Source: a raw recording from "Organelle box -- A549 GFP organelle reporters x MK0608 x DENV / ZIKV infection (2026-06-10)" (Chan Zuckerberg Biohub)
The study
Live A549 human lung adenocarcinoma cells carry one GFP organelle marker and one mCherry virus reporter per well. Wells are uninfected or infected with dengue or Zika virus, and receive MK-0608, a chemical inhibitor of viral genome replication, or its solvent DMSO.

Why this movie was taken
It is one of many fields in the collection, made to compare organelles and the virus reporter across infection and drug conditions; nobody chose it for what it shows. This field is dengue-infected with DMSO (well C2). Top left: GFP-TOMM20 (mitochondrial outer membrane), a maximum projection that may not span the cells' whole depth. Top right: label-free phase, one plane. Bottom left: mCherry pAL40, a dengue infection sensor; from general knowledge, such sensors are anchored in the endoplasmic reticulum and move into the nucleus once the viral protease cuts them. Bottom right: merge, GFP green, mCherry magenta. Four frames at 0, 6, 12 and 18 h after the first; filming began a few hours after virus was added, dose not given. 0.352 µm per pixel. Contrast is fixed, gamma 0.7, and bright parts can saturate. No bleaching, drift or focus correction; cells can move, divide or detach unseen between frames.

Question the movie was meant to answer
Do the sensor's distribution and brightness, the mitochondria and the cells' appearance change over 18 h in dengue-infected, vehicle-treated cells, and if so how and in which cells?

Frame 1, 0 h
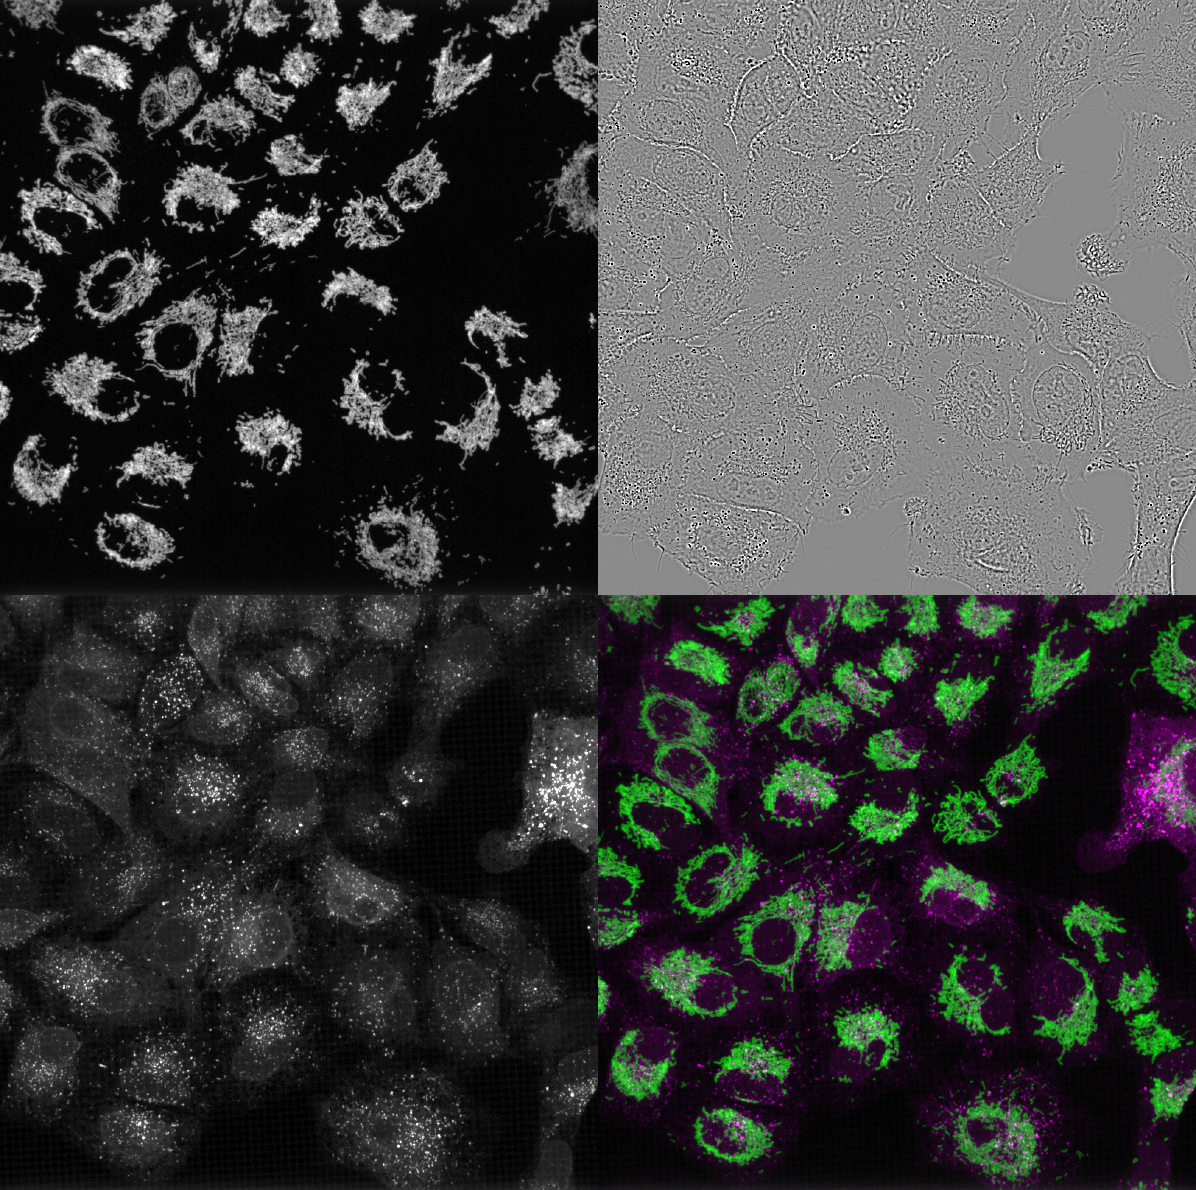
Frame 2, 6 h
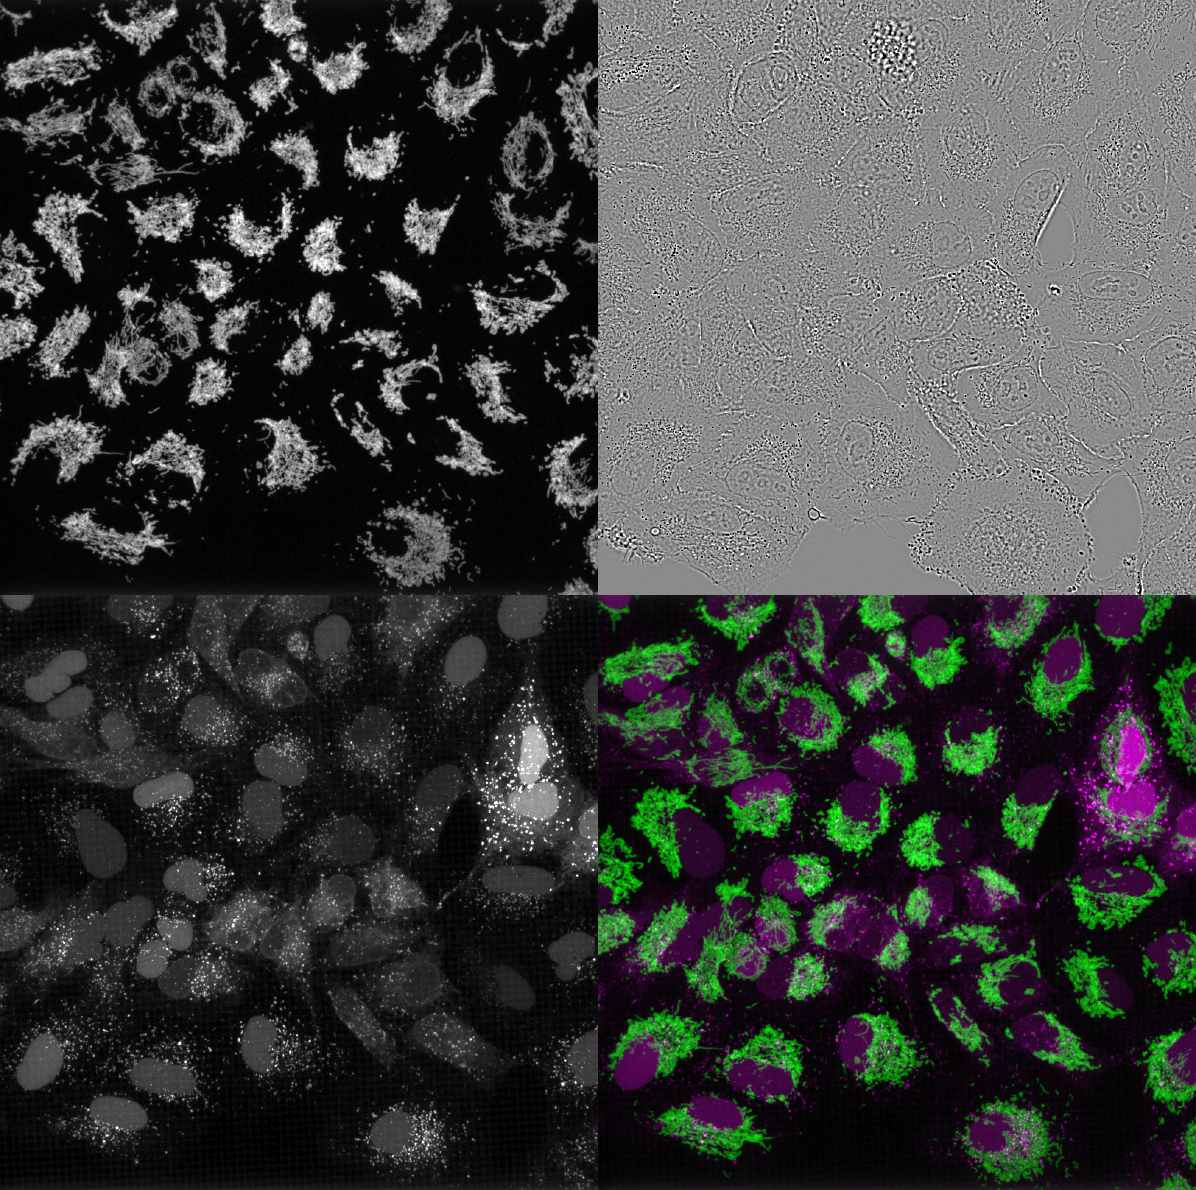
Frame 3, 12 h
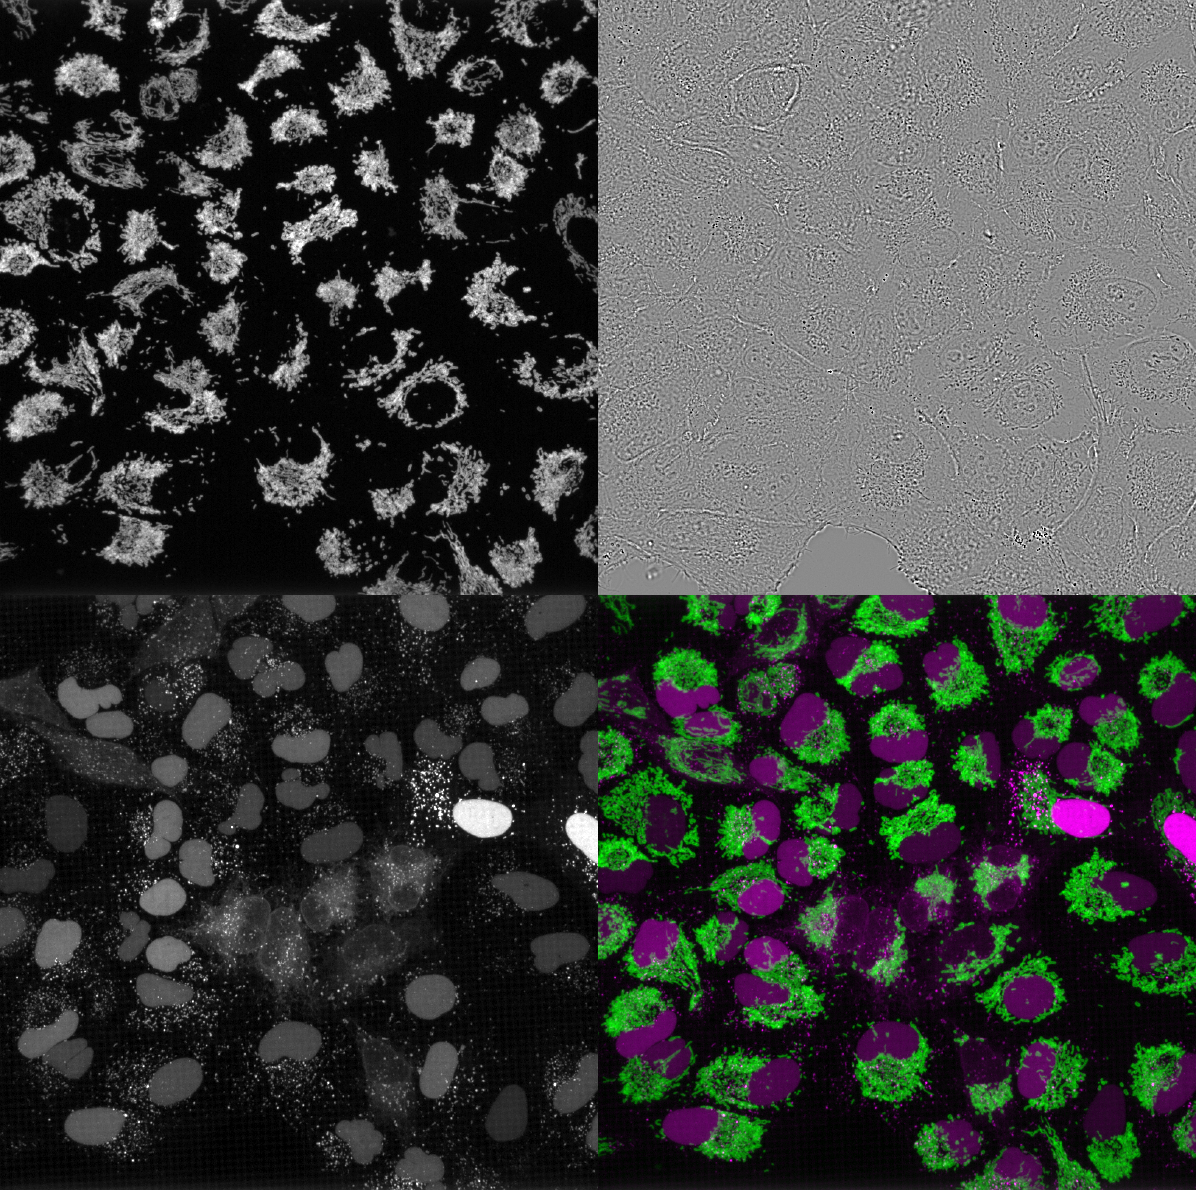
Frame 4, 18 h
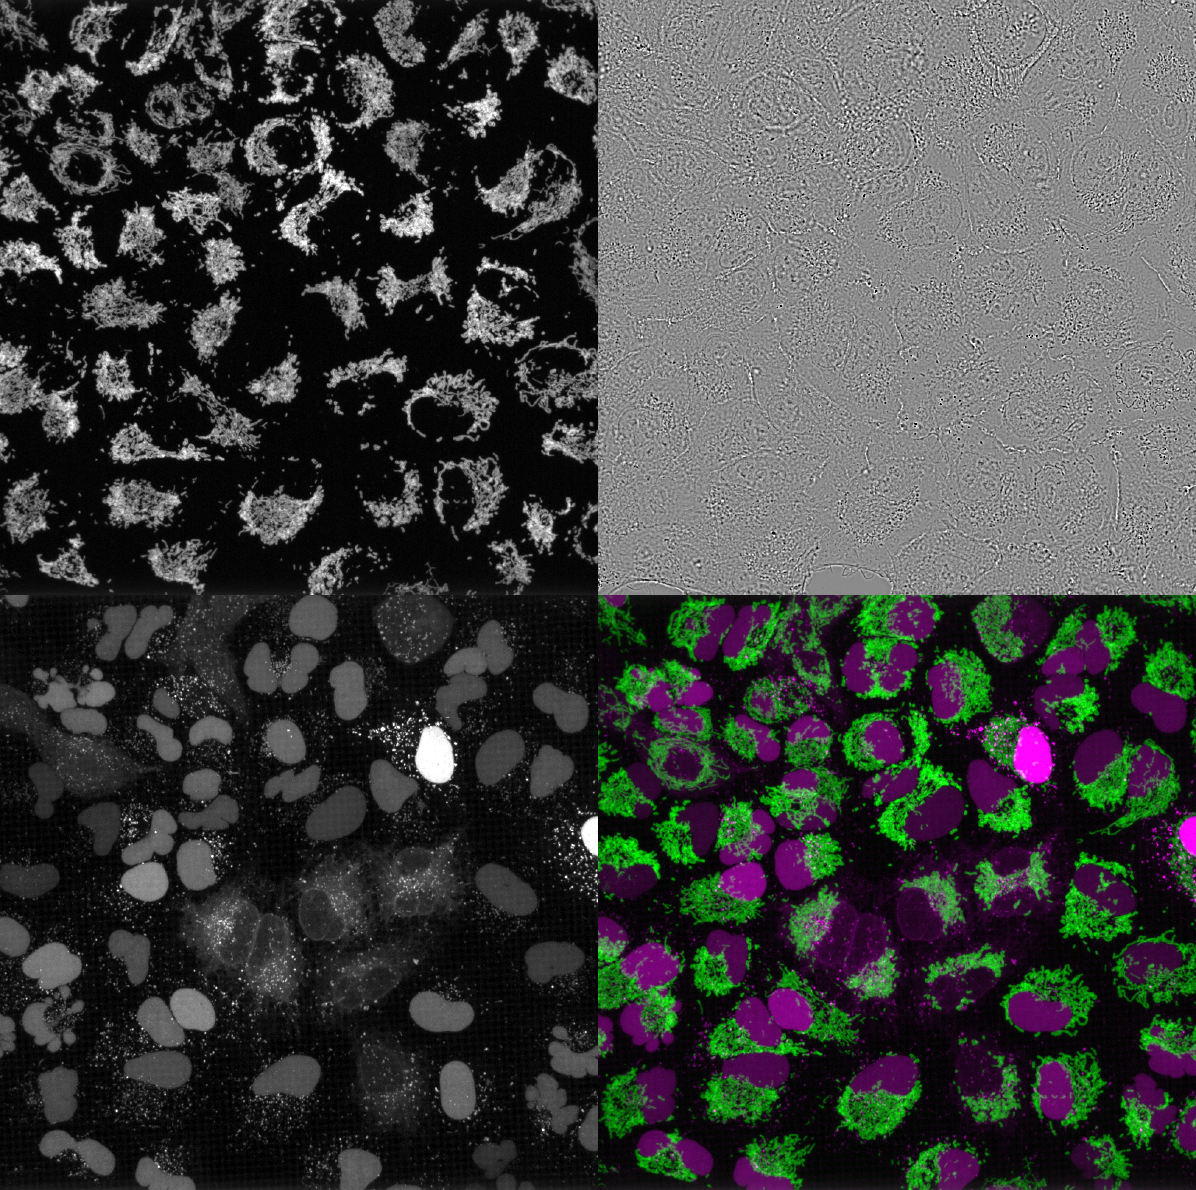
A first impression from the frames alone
Protease-positive nuclei subdivide into many lobes while the cell stays attached. Frames: a few converted cells have nuclei made of many small rounded lobes at 18 h. One was three-lobed at 6 h and more divided later. Each lobe holds sensor evenly, and mitochondria and attachment persist. Knowledge: free mCherry held in each lobe implies a largely sealed envelope, and apoptosis would normally bring shrinkage and detachment. Inference: failed mitosis with micronucleation, lamina weakening or pressure from perinuclear replication membranes could be responsible. Simpler lobing also occurs in unconverted and uninfected cells, so any dengue contribution rests on the extreme, progressive cases.

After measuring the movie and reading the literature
A few dengue-infected cells develop many-lobed nuclei
About five of roughly 45 sensor-positive cells in one dengue-infected field have nuclei made of many small lobes at 18 h, and one of them, followed securely, went from three lobes to many while staying attached; whether the virus causes this was not shown.

Infection specificity, cell-cycle stage and mechanism were not testable: uninfected nuclei are not filled by sensor, there is no DNA or lamin marker, and frames are 6 h apart.

What is seen is a rare nuclear shape. At 18 h about 5 of some 45 sensor-filled nuclei in the main dengue field have roughly five or more rounded lobes (by eye). One of the five is securely followed. Cell A, beside a constant oval neighbour, has three lobes at 6 h, is a notched crescent at 12 h, and becomes two masses with about six small lobes at 18 h. Cell B probably goes from a smooth oval (solidity 0.95) to many lobes (0.62). The other three have no reliable history. One C2_9 cell, G, probably progressed too.

Sensor and area are not halved (A +9% area, B -13%, G -10%), and mitochondria persist in the hollows. The cells still look attached. Sensor in separate pieces is similar, not equal. The slight shrinkage of B and G leaves early death possible.

Several results speak against a dengue-driven process. A C2_9 nucleus was many-lobed at 0 h, before conversion, and another main-field nucleus looks simpler at 18 h than at 6 h. Across C2_15 and C2_9 the median converted nucleus became rounder, not more lobed (imperfect segmentation). The drug-treated infected field has one lobed nucleus too. Mitochondria fill the hollows of simple lobed nuclei as well. In two uninfected fields two- and three-lobed nuclei are common; none clearly has five, but scoring there is weak. All vehicle-treated infected fields come from one well.

Projection: GFP is a maximum projection, and the mCherry mode is not stated. Projection, downsampling and gamma cannot create separate bright lobes in an oval nucleus, but they hide connections between lobes, and rotation of a lobed nucleus could mimic some change between frames. I cannot say whether pieces are lobes or micronuclei.

My favoured inference is moulding of soft A549 nuclei around a perinuclear cluster (0.5), overlapping with ordinary pleomorphism (0.45). A hidden slippage or aberrant mitosis (0.3) remains open, especially for A, which ends with two mitochondrial clusters.

The record reports no results. The nearest paper opened, PMC8699624, describes bean-shaped nuclei beside Zika viroplasms and similar dengue viroplasms. PMC7354628 covers nucleoporin damage, and PMC13672370 microtubule-driven deformation after slippage. What remains new is live many-lobing in one secure and two probable dengue-infected cells: an extreme case of known nuclear deformation, of modest interest.

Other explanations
These overlap, so the probabilities need not sum to one.
1. Baseline A549 pleomorphism made more visible by nuclear filling: 0.45. For: 2-3 lobes in uninfected fields; F lobed before conversion; no increase in population solidity measures in C2_15 or C2_9. Against: A, and probably B and G, became more lobed during filming.
2. Hidden aberrant mitosis or slippage with micronucleation: 0.3. For: A's two masses, small pieces, 6 h gaps; slippage gives deformable nuclei (PMC13672370). Against: A had intermediate lobed shapes and its sensor was not halved; slippage would also conserve content, so this does not exclude it.
3. Protease damage to lamina or pores: 0.1. For: published nucleoporin effects. Against: sensor is retained; many bright nuclei are smooth by eye (no correlation was measured); F precedes conversion.
4. Early apoptosis or other death: 0.1. For: B and G shrank 10-13%, and the extreme shapes are mostly in the last frame. Against: mitochondria remain, cells remain attached, F kept its lobes for 18 h.
5. Projection or rotation changing a lobed nucleus's outline: 0.1 for the apparent progression; under 0.05 for the existence of lobes.

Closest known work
Nearest: PMC8699624 (opened in passages). Zika-infected nuclei are concave, bean-like beside the viroplasm, and DENV-2 forms similar viroplasms. Same: nucleus deformed beside a perinuclear compartment. Differs: one concavity, fixed cells. Left as new: only live progression to many lobes in 1 secure and 2 probable dengue cells.
PMC7354628 (opened): DENV/ZIKV protease and nucleoporins; distended envelope; cites kidney-shaped nuclei and NS3-lamin extrusion sites in Zika. Differs: no live multi-lobing in the passages read.
PMC13672370 (opened): slippage gives soft nuclei deformed by microtubules. Differs: no virus.
PMC10754076 (opened), PMC13288479 (opened), PMC9640912 (opened): perinuclear flavivirus membranes, or a dengue sensor; no nuclear lobing in the passages found. 
PMC13517270 (opened): no match for lobing words.
PMC3206950 (not opened; abstract only): interphase nuclear budding and micronuclei, non-viral.

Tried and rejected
Fixed-threshold segmentation merged nuclei and picked up non-nuclear objects in uninfected fields; not used. The distance-transform lobe counter and erosion count missed visible cases (B, F), so their nulls are not evidence. A check boxes include neighbours; a check was preferred, though its A boxes may also clip or include a sliver of neighbour. The lower-right nuclei could not be tracked because they cross the border. Contrast-equalised uninfected frames did not permit a reliable count. Two dengue and two uninfected + drug movies were left unopened at the five-movie limit.

